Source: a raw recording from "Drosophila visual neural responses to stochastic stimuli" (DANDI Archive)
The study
The authors change ion channel expression in single cell types of the fruit fly motion detection circuit, to ask how the timing of excitatory and inhibitory inputs relates to the speed tuning of direction-selective T4 and T5 cells. T4 receives excitation from Mi1 and Tm3 and inhibition from Mi4 and CT1.

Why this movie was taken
It is one of many recordings of Tm3 neurons, made in control flies and in flies with altered channels; nobody chose it for what it shows. This living female fly expresses the bacterial sodium channel NaChBac in Tm3. One panel shows two-photon fluorescence of GCaMP6f in Tm3 in the optic lobe (brighter when calcium rises; excitation 930 nm). The session used visual stimuli, but what was shown in this clip is not stored. The excerpt lasts 59.69 s: 195 frames, each averaging 4 raw frames, timed at the stated 13 Hz (the series header says 3 Hz, taken as an error). Frames appear already motion-corrected, so jumps and black margins can occur; 64 raw frames were moved back. Smoothing is 1 px and contrast is fixed for this movie only. Stripes or uniform flicker are probably stray stimulus light. Scale is not recorded; the view may be rotated or mirrored.

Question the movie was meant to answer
How does calcium in Tm3 neurons expressing NaChBac vary over time during a visual stimulus session, and where in the field?

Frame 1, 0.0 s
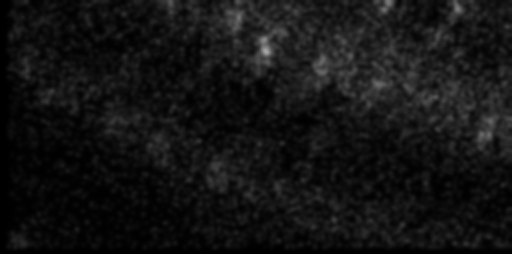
Tm3 neurons are columnar cells of the optic lobe that report brightening. Other work shows that light hyperpolarises their lamina input L1, whose glutamate is inhibitory, so Tm3 depolarises; GABA receptors and parallel routes also help, since Tm3 still responds to light after knockdown of its own glutamate-gated chloride channel (PMC6845231). Their axons cross the medulla with arbors in several layers, excite T4 dendrites in M10, probably with acetylcholine (PMC5435463), and continue into the lobula. Because Tm3 is a fast excitatory input to T4, changing its membrane should shift excitation relative to inhibition from Mi4 and CT1. Here Tm3 carries NaChBac, a voltage-gated sodium channel that opens on depolarisation and inactivates slowly. It could enlarge or prolong responses, but in Kenyon cells it suppresses spiking and calcium influx (PMC12487611), so the sign of its effect cannot be assumed. GCaMP6f reports the resulting calcium, more slowly than voltage.

At this moment most Tm3 processes hold little calcium relative to this movie's range. The signal forms two roughly parallel bands with a darker gap between them, probably two arbor layers of the same cell population, though the layers cannot be named from this view. The stronger band contains several separate bright spots, probably terminals or arbors of individual columns, while the other band is faint and patchy. A single frame cannot separate higher calcium from more indicator or denser neurites, so whether any spot is active remains open.

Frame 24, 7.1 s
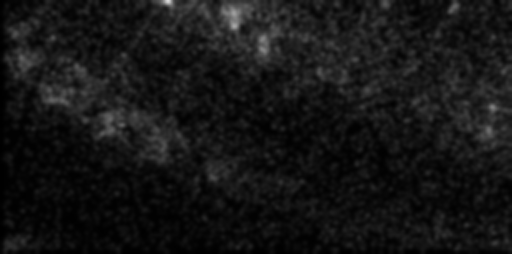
A group of neighbouring Tm3 columns has just raised its calcium, after nearly 7 s in which the population only flickered around a low, slightly sinking baseline. The rise came within the last 0.3 s: four or so adjacent clumps at one end of the fainter band roughly doubled their signal together between 6.8 and 7.1 s, while the rest of that band stayed near baseline. Some of this band's earlier faintness was therefore low calcium rather than sparse arbors.

In the other band, the spots toward the same end also brightened, whereas the middle of that band did not change. If the bands are two arbor layers of the same cells, depolarisation is probably reaching both in one set of columns. Because medulla columns map visual space, a local brightening in their receptive fields would fit, and NaChBac could alter the response, but spontaneous NaChBac-driven depolarisation is also possible without the stimulus record. Tissue movement is less likely, since the clumps hold nearly the same positions, though a small focus shift cannot be excluded.

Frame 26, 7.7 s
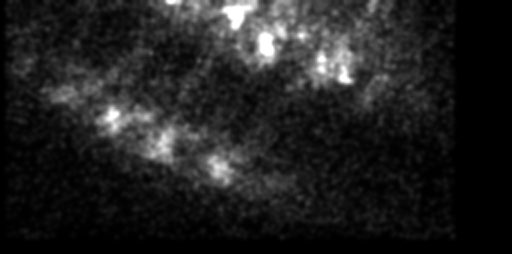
Calcium activity is now advancing from column to column through the Tm3 population, in the same direction along both bands. In the fainter band, the clumps in the middle of the active group brighten by 7.4 s, the next one along doubles again by 7.7 s, and the clump nearest the starting end falls back. In the stronger band, two spots surge first and the neighbouring pair follows only by 7.7 s.

This order fits a bright edge or bar sweeping across the retinotopic columns, each releasing its Tm3 from L1 inhibition in turn, though activity spreading between columns remains possible. The matching direction supports two arbor layers of the same columns. NaChBac may change the size of each rise, but only control flies could show that.

The fly's brain shifted during this interval, so focus may alter some intensities and the far columns are out of view; focus alone poorly explains the shared, ordered progression.

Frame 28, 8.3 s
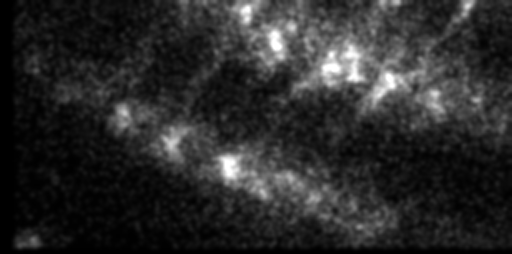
The calcium wave keeps moving through the Tm3 columns in the same direction, supporting sequential recruitment over one synchronous burst. In the stronger band, the next two columns climb steeply between 7.7 and 8.0 s, and both rise further by 8.3 s as the two spots that led the surge fade. In the fainter band, the clumps near the starting end decline, the leading clump peaks at 8.0 s, and the stretch ahead of it brightens diffusely. The bands keep step: columns facing each other across the gap peak at nearly the same moment, as arbors of the same cells should.

A moving bright edge or bar remains the likeliest cause. Most of each column's rise takes 0.3 to 0.6 s, and columns about to fall overlap with those still climbing, so several stay elevated together; slow GCaMP6f decay, lasting light or prolonged NaChBac current could each contribute.

The brain shifted again, bringing more far columns and a thin neurite into view, so only columns already visible at 7.7 s count as newly active, and focus may inflate their rise.

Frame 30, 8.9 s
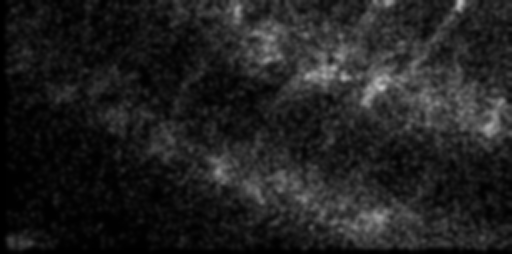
The calcium wave has reached the far columns, and the Tm3 columns behind it are losing calcium in the order they gained it. In the stronger band, the middle cluster that peaked at 8.0 s has lost more than half its rise by 8.9 s, the next column has just begun to drop, and columns farther along have brightened. By 8.9 s the last one in view is at its peak. In the fainter band, the former leading clump fades over the same 0.6 s, and the far end gains a local peak. The same order in both bands still favours a moving bright edge or bar, although activity spreading between columns is not excluded.

Along the wave, a column takes roughly 0.6 to 0.9 s to lose half its rise. That is slower than GCaMP6f alone in hippocampal dendrites, where half-decay is about 0.3 s (PMC5138832), so calcium entry probably tapers after each column is recruited instead of stopping at once. There is no sign of a seconds-long NaChBac plateau; plateaus of one or two tenths of a second, as seen in other NaChBac-expressing neurons, would be hidden at this rate. Tissue shift and blur may exaggerate the fading of the compact foci, since an isolated patch away from both bands dims too, but they poorly explain the opposite rise in the far columns.

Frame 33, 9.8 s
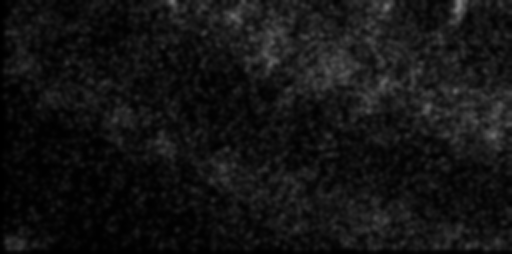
The Tm3 columns are clearing their calcium, and no new wave follows within this interval. Most middle columns of the stronger band drop clearly by 9.2 s, while the far column, among the last recruited, remains conspicuous and fades later. The fainter band's far peak also declines, leaving both bands dim and patchy by 9.8 s, close to their level before the wave.

If a bright edge or bar drove the wave, it has probably passed, or the response has adapted; renewed L1 inhibition could help repolarise Tm3. Calcium extrusion and unbinding from GCaMP6f would then lower the signal. NaChBac evidently does not hold these columns in a seconds-long plateau here, though it could still prolong the response modestly.

A thin neurite beyond the stronger band fades along with the columns. It is probably a Tm3 axon carrying the same indicator, so its dimming can be falling calcium as well as focus. The isolated patch settles only slightly above its earlier level.

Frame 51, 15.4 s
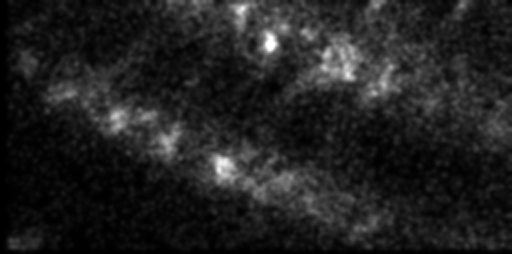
A second calcium event is crossing the Tm3 columns, this time recruiting them from both ends toward the middle. Both bands stay near baseline until about 14.2 s. At 14.5 s the far end rises, in both bands, where the first wave finished. By 14.8 to 15.1 s the clumps near the first wave's starting end of the fainter band follow, reaching most of their peak while the middle columns are still low. The middle of both bands then rises together by 15.4 s, as the far end dims.

The order differs from the first wave, which weakens the idea of spread from one fixed, spontaneously active site. It suits a bright shape crossing the receptive fields along another path, or two edges, better than a simple reversal of the same bar. Tm3 is not thought to be direction-selective, since T4 first extracts direction from non-selective inputs (PMC6917495), so any direction should recruit it.

The several seconds of quiet argue against continuous NaChBac-driven firing. The isolated patch brightens too, so some focus change is likely, but focus cannot explain a rise that starts at opposite ends. The "fainter" band now nearly matches the other, so that label described mostly low calcium.

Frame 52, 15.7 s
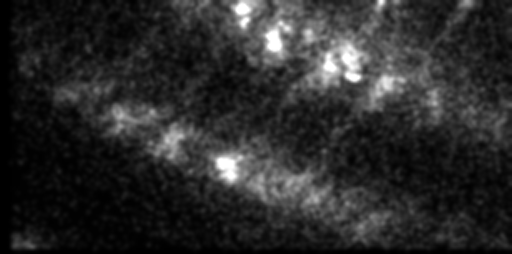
Calcium is still climbing in the middle Tm3 columns, which gain it nearly together without a travelling front. In the stronger band, a large middle cluster brightens sharply within 0.3 s and resolves into three or so compact foci, while its neighbours on both sides also rise. These foci may be varicosities or terminals where calcium entry is concentrated. In the fainter band, the middle clump rises by about a third and the stretch toward the far end climbs too, whereas the columns nearest the starting end hold steady or dim.

The near-synchronous rise means that the middle columns see the brightening at almost the same moment, as they would if an edge lay roughly parallel to their row of receptive fields, or if a broader stimulus reached several together. Columns may also differ in response size or delay. NaChBac could amplify the rise where depolarisation crosses its threshold.

The brain has shifted slightly and a thin neurite has sharpened, so improved focus may inflate the foci, although the neurite is probably a Tm3 axon that brightens with calcium itself; the dimming at the starting end argues against uniform gain.

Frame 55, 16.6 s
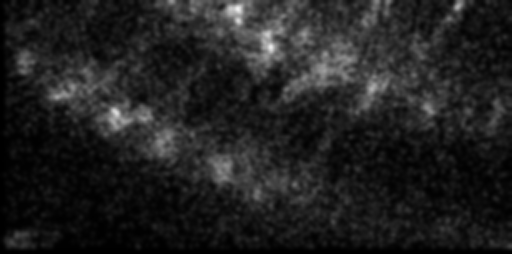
The Tm3 columns are now losing calcium in an orderly sequence, beginning at the far end and ending where the first wave began. In the stronger band, the middle cluster stays high until 16.0 s, then loses most of its calcium by 16.6 s, while the two spots nearer the starting end are still strong at 16.3 s and fade a little later. In the fainter band, the stretch toward the far end dims first, then the middle clump. The next clumps hold longer, and the outermost columns rise a second time by 16.6 s, so peak calcium shifts along the band.

The rise had no such order in the middle columns, so it is the trailing side of this event that travels opposite to the first wave. A bright shape leaving the receptive fields toward that end fits best, with the second rise at the outermost columns marking its exit, although spread between columns remains possible. Half of the rise is lost in about 0.5 to 0.8 s, so NaChBac shows no long plateau here.

Focus shift probably blurs the foci and exaggerates their fall, but cannot easily explain the simultaneous rise at the outer end.

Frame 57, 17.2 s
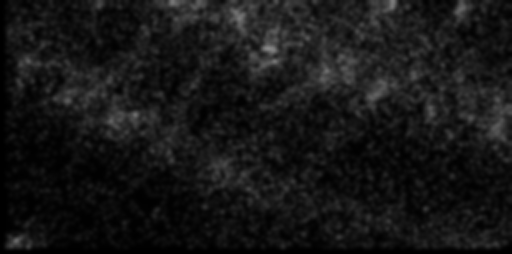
The Tm3 columns are now clearing the calcium from the second event, in the same order in which they began to fall. In the fainter band, the middle clump has largely faded by 16.9 s, while clumps closer to the first wave's starting end hold longer and dim by 17.2 s. The stronger band fades in that order too, but with only a tenth or two of a second between its middle cluster and its leading spots. If a bright edge or bar has left these receptive fields, calcium entry has probably ended and extrusion is catching up. The repeated fall within a second or so again shows no seconds-long NaChBac plateau.

The last column in view at the far end of the stronger band instead brightens modestly as its neighbours dim. This could be fresh activity, but the tissue shift had just carried that column to the edge of view, so its return is the likelier cause. The isolated patch persists, so the fading is not uniform signal loss, though focus may exaggerate it.

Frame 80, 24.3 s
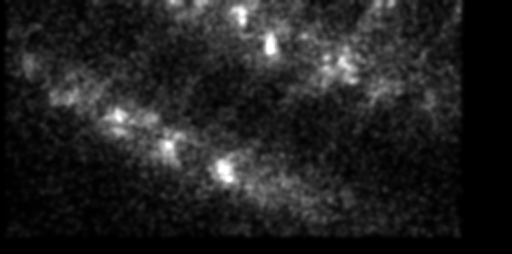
A third calcium event has recruited Tm3 columns in both bands after roughly 6 s of quiet. Between 17.2 and 23.7 s the columns only flickered near baseline; a slight shared brightening near 20 s faded within a second. At 24.0 s the clumps nearest the first wave's starting end of the fainter band lead, already near their full signal, while the middle of both bands has barely moved. By 24.3 s the next clump along has overtaken them, and the leading spots and middle cluster of the stronger band are strongly elevated.

The order is that of the first wave, but faster: each clump follows its neighbour within about 0.1 s. A bright edge or bar crossing the retinotopic columns fits, and the three events come about 8 s apart, a regularity that suits a stimulus schedule, although periodic NaChBac-driven depolarisation could also produce it. The quiet gap shows that Tm3 recovers between responses despite NaChBac.

A large tissue shift now removes the far columns and the isolated patch from view; refocusing may sharpen the foci, but the ordered rise across both bands is probably mostly calcium.

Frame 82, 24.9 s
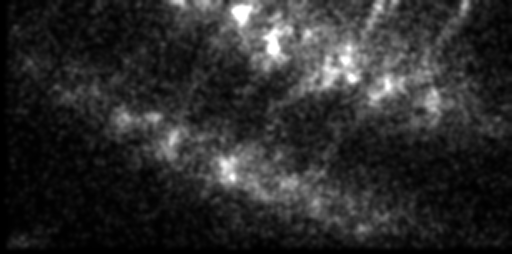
The third calcium event moves on through the Tm3 columns in the first wave's direction. In the fainter band, the clumps near the starting end lose calcium by 24.6 s and more by 24.9 s. The leading clump dims later, while the diffuse stretch beyond it brightens. In the stronger band, the middle cluster and the next two columns along rise by 24.6 s, and those two columns peak at 24.9 s.

This fits a bright edge or bar passing across the retinotopic columns, now covering the visible stretch in about half the time of the first wave, as a faster bar or one lying at another angle would. A varying site of spontaneous NaChBac activity remains possible. The leading spots of the stronger band also stay high to 24.9 s, later than the starting clumps of the fainter band. That need not break the sequence: the axons run obliquely across the gap, so these spots belong with clumps farther along the fainter band.

Thin neurites stand out as the tissue shifts. They may be better focused, but as probable Tm3 axons they should also brighten with calcium; dimming at the starting end argues against uniform gain.

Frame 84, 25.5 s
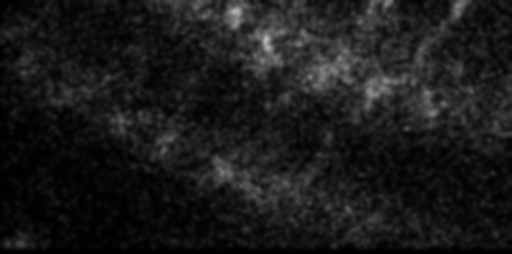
The Tm3 columns are clearing the third event's calcium, in sequence along the fainter band and almost together along the stronger one. In the fainter band, the clumps nearest the starting end are the first to empty, the leading clump is clearly outlasting them at 25.2 s, and the diffuse stretch beyond it goes last, so half-fall spreads over about 0.8 s from end to end. The leading spots and middle cluster of the stronger band drop by 25.2 s and further by 25.5 s, nearly in step with the columns farther along.

The ordered clearing fits travel in the first wave's direction. The stronger band spans fewer columns here, since those matching the starting clumps lie beyond the view, and so it samples less of the delay. A broader brightening of the middle columns would also shorten it.

Calcium entry has probably ended, leaving extrusion and GCaMP6f unbinding to lower the signal; NaChBac again sustains no long plateau. Defocus may exaggerate the drop, but the persisting isolated patch and one thin neurite argue against uniform signal loss.

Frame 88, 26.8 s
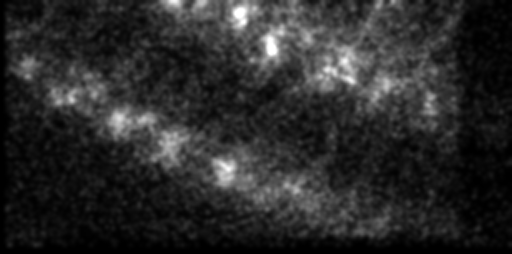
The third calcium wave reaches the far Tm3 columns, and then the whole population rises at once as the light reaching the brain appears to step up. While the middle of both bands falls to its dimmest by 26.2 s, the far ends of both brighten, completing the crossing of the retinotopic columns.

The new rise starts at 26.5 s and strengthens by 26.8 s across nearly all columns in view, including the leading spots and the outer clumps of the fainter band. In the same 0.3 s the unlabelled tissue beside the bands doubles its signal. Tm3 calcium cannot do that there, so stray light from the display probably jumped, and the columns are probably giving an ON response to a broad brightening. The stray light itself adds far less than the columns gain, so most of their rise is calcium. The synchrony fits a change in the whole visual field better than a bar or spontaneous NaChBac activity, and shows that Tm3 can be recruited again within about a second.

A large tissue shift removes the far columns and isolated patch from view at 26.8 s and may sharpen the foci, but it did not cause the rise already under way at 26.5 s.

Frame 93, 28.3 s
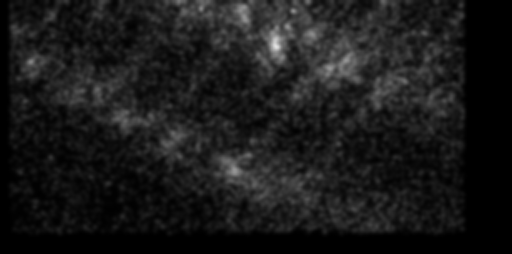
The Tm3 columns are now losing calcium together although the light step persists, so their ON response is adapting. The signal stays high at 27.1 s, then declines in steps through 28.3 s in both bands, with no peak travelling toward either end, while the unlabelled tissue keeps about twice its earlier signal. The leading clump of the fainter band and one leading spot of the stronger band hold out longest, probably because they started brightest or clear calcium more slowly.

A shared rise and fall under steady light fits a transient response to the onset of brightness. Other work saw a similar course in Mi1, the parallel T4 input, whose calcium decays to a plateau within 2 s of light onset (PMC6845231). Half of the rise is lost about 1 s after the peak, somewhat slower than the 0.5 to 0.9 s typical of the sweeps. Drive to Tm3 may taper as the response adapts, or NaChBac may modestly prolong calcium entry.

The elevation lasts several frames, so refocusing alone is a poor explanation. The tissue remains shifted and the isolated patch is out of view, so slow defocus could still contribute to the fading.

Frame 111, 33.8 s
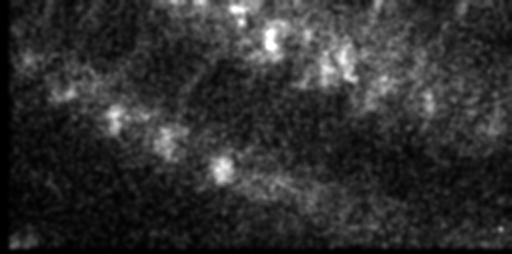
The Tm3 columns have adapted to the light step and are now driven up again together. Both bands dim until about 29.2 s and stay low to 31.1 s. Calcium then climbs from 31.4 s, about 5 s after the light step, to a first high near 32.5 s, dips at about 33 s, and is high again at 33.8 s.

Leading spots, middle cluster and far columns of the stronger band rise with the clumps of the fainter one, showing no travelling peak. As the rise begins, the unlabelled tissue starts to fluctuate more than twice as much from frame to frame, swinging above its steady level, and its peaks near 32.3 and 33.8 s coincide with high calcium. The display is therefore probably flickering across the visual field, and the uneven course of Tm3 calcium probably follows it. Tm3 responds more to brightening than to dimming, so flicker around a constant mean should raise its average calcium. Control flies from this study, without NaChBac, show similar broad rises, so NaChBac is not needed to explain this one.

The columns gain far more than the stray light adds. The isolated patch changes much less, arguing against uniform gain.

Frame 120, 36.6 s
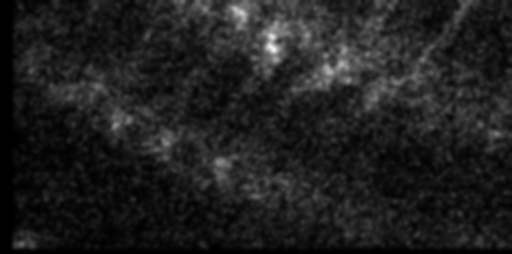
The Tm3 columns keep their calcium high for most of this interval and begin to lose it only at the end. Both bands sag slightly at 34.5 s, recover at 35.1 s, dip at 35.7 s and fall clearly by 36.6 s, with no peak travelling along either. The elevated phase that began near 31.4 s has thus lasted about 5 s. The leading spots of the stronger band stay brightest, probably because those arbors hold more indicator or more resting calcium.

The recovery at 35.1 s coincides with another peak in the stray light across unlabelled tissue, so it is probably a response to a bright moment of a flickering display, with a small part added by the light itself. A calcium level kept up by repeated inputs fits this phase better than one long depolarisation, although NaChBac could help neighbouring responses merge.

A thin neurite beyond the middle cluster varies in clarity, so focus may contribute to single dips. The net decline across both bands, with the neurite sharp at the end, is probably falling calcium as the drive weakens.

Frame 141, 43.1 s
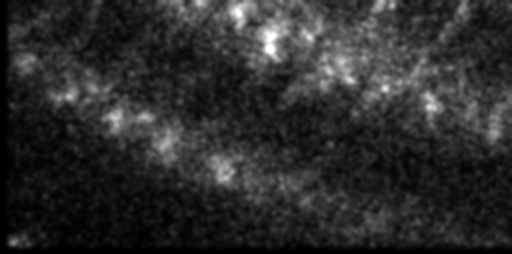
The Tm3 columns sink to a low and are then recruited together in another broad calcium rise. Both bands lose most of their calcium by about 38.2 s and drift lower through 41.2 s, while the stray light in unlabelled tissue stays raised but nearly steady. A steady bright field therefore leaves Tm3 quiet. By 41.8 s the leading spots and middle cluster of the stronger band have risen with most clumps of the fainter one. By 43.1 s these columns are brighter still, and the far columns of the stronger band have joined them.

The rise comes about 10 s after the previous one, again as the stray light begins to fluctuate, including a dimming below its steady level at 42.2 s when calcium dips in both bands. Display flicker that alternates with steady light, roughly 5 s each, probably sets this rhythm; control flies in the same study show the same cycle without NaChBac. The far columns lag by under a second, so unequal delays or uneven light across the field are likely.

The neurite reappears by 43.1 s, so refocusing may add to the later gain, but the isolated patch is still dim at 41.8 s, which supports a real calcium rise by then.

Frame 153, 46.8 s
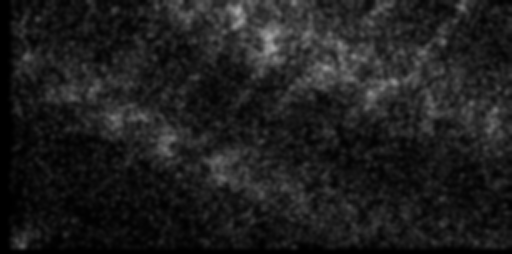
The Tm3 columns hold the broad calcium rise through 46.5 s, about 5 s in all since it began near 41.5 s, then lose it together. The stronger band's leading spots and middle cluster fluctuate but stay elevated until 46.5 s and drop abruptly by 46.8 s. The fainter band dips at 43.7 s, recovers, then falls at the same moment, with no travelling peak. The neurite beyond the middle cluster stays visible at the end, so defocus poorly explains the fall.

Such a long elevation needs continuing calcium entry: the final drop takes most of the signal within 0.3 s, so GCaMP6f could not hold it up for seconds. Repeated brief inputs that merge are the likely source, since stray light fluctuates strongly in unlabelled tissue throughout this phase. A NaChBac plateau is not required, because control Tm3 in this study also stays elevated for about 5 s at a time. The abrupt end also suggests that NaChBac adds little lasting depolarisation once the drive stops.

Thin processes run partway across the gap between the bands at 44.3 to 45.5 s. They are probably Tm3 axons, which would support two arbor layers of the same cells.

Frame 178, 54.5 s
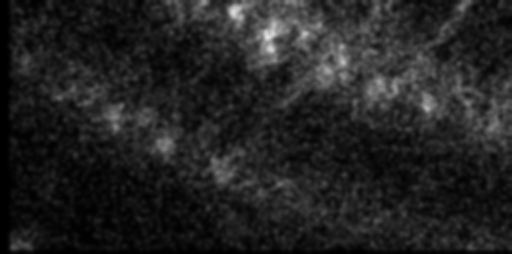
The Tm3 columns empty, show one weak swell, and are then recruited together again. Both bands are low by 47.1 s, regain a little calcium between about 48 and 49.2 s, and reach their minimum near 50.5 s. Calcium starts up again by 52.0 s and is high by 52.6 s in the leading spots and middle cluster of the stronger band and most clumps of the fainter one, about 10 s after the previous rise. Stray light in unlabelled tissue is steady through the low phase and fluctuates strongly again from 52 s, so renewed display flicker is the likely drive. The weak swell has no such match and may be spontaneous or a small stimulus change.

Calcium dips in both bands at 53.8 s, then partly recovers. By 54.5 s the fainter band has given up more of its rise than the stronger one, while the far columns, which rose about a second later than the leading spots, stay high. This fits broad brightening with unequal delays better than a narrow bar. The bands' divergence could mean that calcium clears differently in each arbor layer, or that focus favours one.

A thin process, probably an axon, stands out from the middle cluster into the gap; the isolated patch stays dim, arguing against uniform gain.

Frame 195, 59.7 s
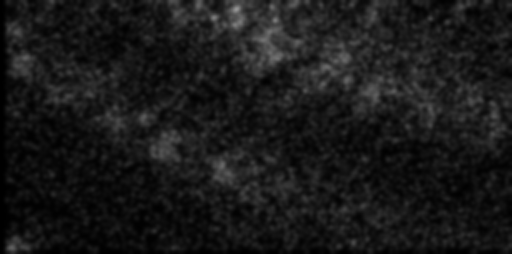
The Tm3 columns reach the peak of this broad calcium rise, then lose it together and end the clip low. Both bands brighten by 55.4 s and peak near 56.3 s, including the far columns and the outer clumps of the fainter band. They then fall from 56.6 s to a low at 57.8 s, with no travelling peak, so this elevated phase too lasted about 5 s. The stronger band's middle cluster outlasts most of the fainter band at 57.2 s, perhaps through slower clearance or later input. Because the fainter band recovered by 55.4 s, its easing at 54.5 s is poor evidence for layer-specific clearance.

Stray light in unlabelled tissue swings strongly up to the calcium peak and then settles, while its mean stays up. Tm3 therefore probably follows the flicker and falls quiet in steady light, as control Tm3 does in the same study.

A weaker rebound at 58.8 s fades by 59.7 s; stray light does not change with it and the neurite stays faint, so a small depolarisation is likelier than refocusing. A thin neurite remains visible at 57.8 s and the isolated patch persists, so the main fall is probably calcium. Without matched stimuli, NaChBac's contribution stays unresolved.

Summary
Tm3 neurons relay brightening: in other work, light releases them from L1 inhibition and they excite T4. Here GCaMP6f reports their calcium in two bands, probably two arbor layers of the same columns, joined by thin axons across the gap.

Calcium stayed low until 6.8 s, then a wave passed along both bands and cleared by 9.8 s. A second event, 14.5 to 17.2 s, began at both ends, filled the middle almost at once and cleared in the opposite direction to the first. A third (24.0 to 26.2 s) followed the first direction about twice as fast. The three peaked about 8 s apart. At 26.5 s stray light in unlabelled tissue doubled and stayed up; all columns rose together and adapted within about 2 s. Thereafter broad elevations of about 5 s alternated with lows of about 5 s: high at roughly 31.4 to 36.3, 41.5 to 46.5 and 52 to 56.6 s, whenever the stray light fluctuated strongly. The clip ends low.

The waves suit moving bright edges or bars, and the later rhythm suits full-field flicker alternating with steady light. Columns typically lost half their rise in 0.5 to 0.9 s during the waves. Tissue shifts altered focus and changed some intensities.

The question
The movie answers this largely. Calcium in NaChBac-expressing Tm3 varies as separate events on a low baseline, concentrated in column-sized clumps along both bands; the gap varies much less. Frames at 7.1 to 8.9 s and 24.0 to 26.2 s show ordered activity along the columns; 14.5 to 16.6 s shows recruitment from both ends; 26.8, 33.8, 43.1 and 56.3 s show shared activity. Lows at 0.0, 9.8, 41 and 59.7 s show that calcium recovers.

Two control flies from the same study, without NaChBac, show the same cycle of about 10 s, with stray light again fluctuating more while calcium is high. The broad rises therefore do not need NaChBac. Its effect on size or timing cannot be read, because indicator level, display contrast and stimulus section differ between clips. Far columns are less certain, since some frames lose them (24.3 s). The stimulus is inferred from stray light, not recorded. All durations assume the 13 Hz rate.

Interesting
1. Waves crossed the columns in different orders. This could mean that Tm3 follows edges whatever their direction, as expected before direction selectivity arises in T4, or that activity starts at varying sites. Confidence is high for the orders, moderate for a visual cause. Test by aligning traces to the stimulus, mapping receptive fields and recording in darkness.

2. Tm3 answered the light step with a rise lasting about 2 s, fell quiet in steady light, and rose again only with flicker. This suggests that it signals changes in brightness more than its level. Confidence is high for the sequence, moderate for the flicker. Test with recorded full-field steps and flicker of set contrast, in NaChBac and control flies.

3. NaChBac left no obvious seconds-long plateau: the broad rise at 46.5 s lost most of its signal within 0.3 s. NaChBac may act over too short a time to see here, or the cells may compensate; in Kenyon cells it even reduces excitability (PMC12487611). Confidence is low. Test with voltage imaging, identical stimuli and a non-conducting channel.

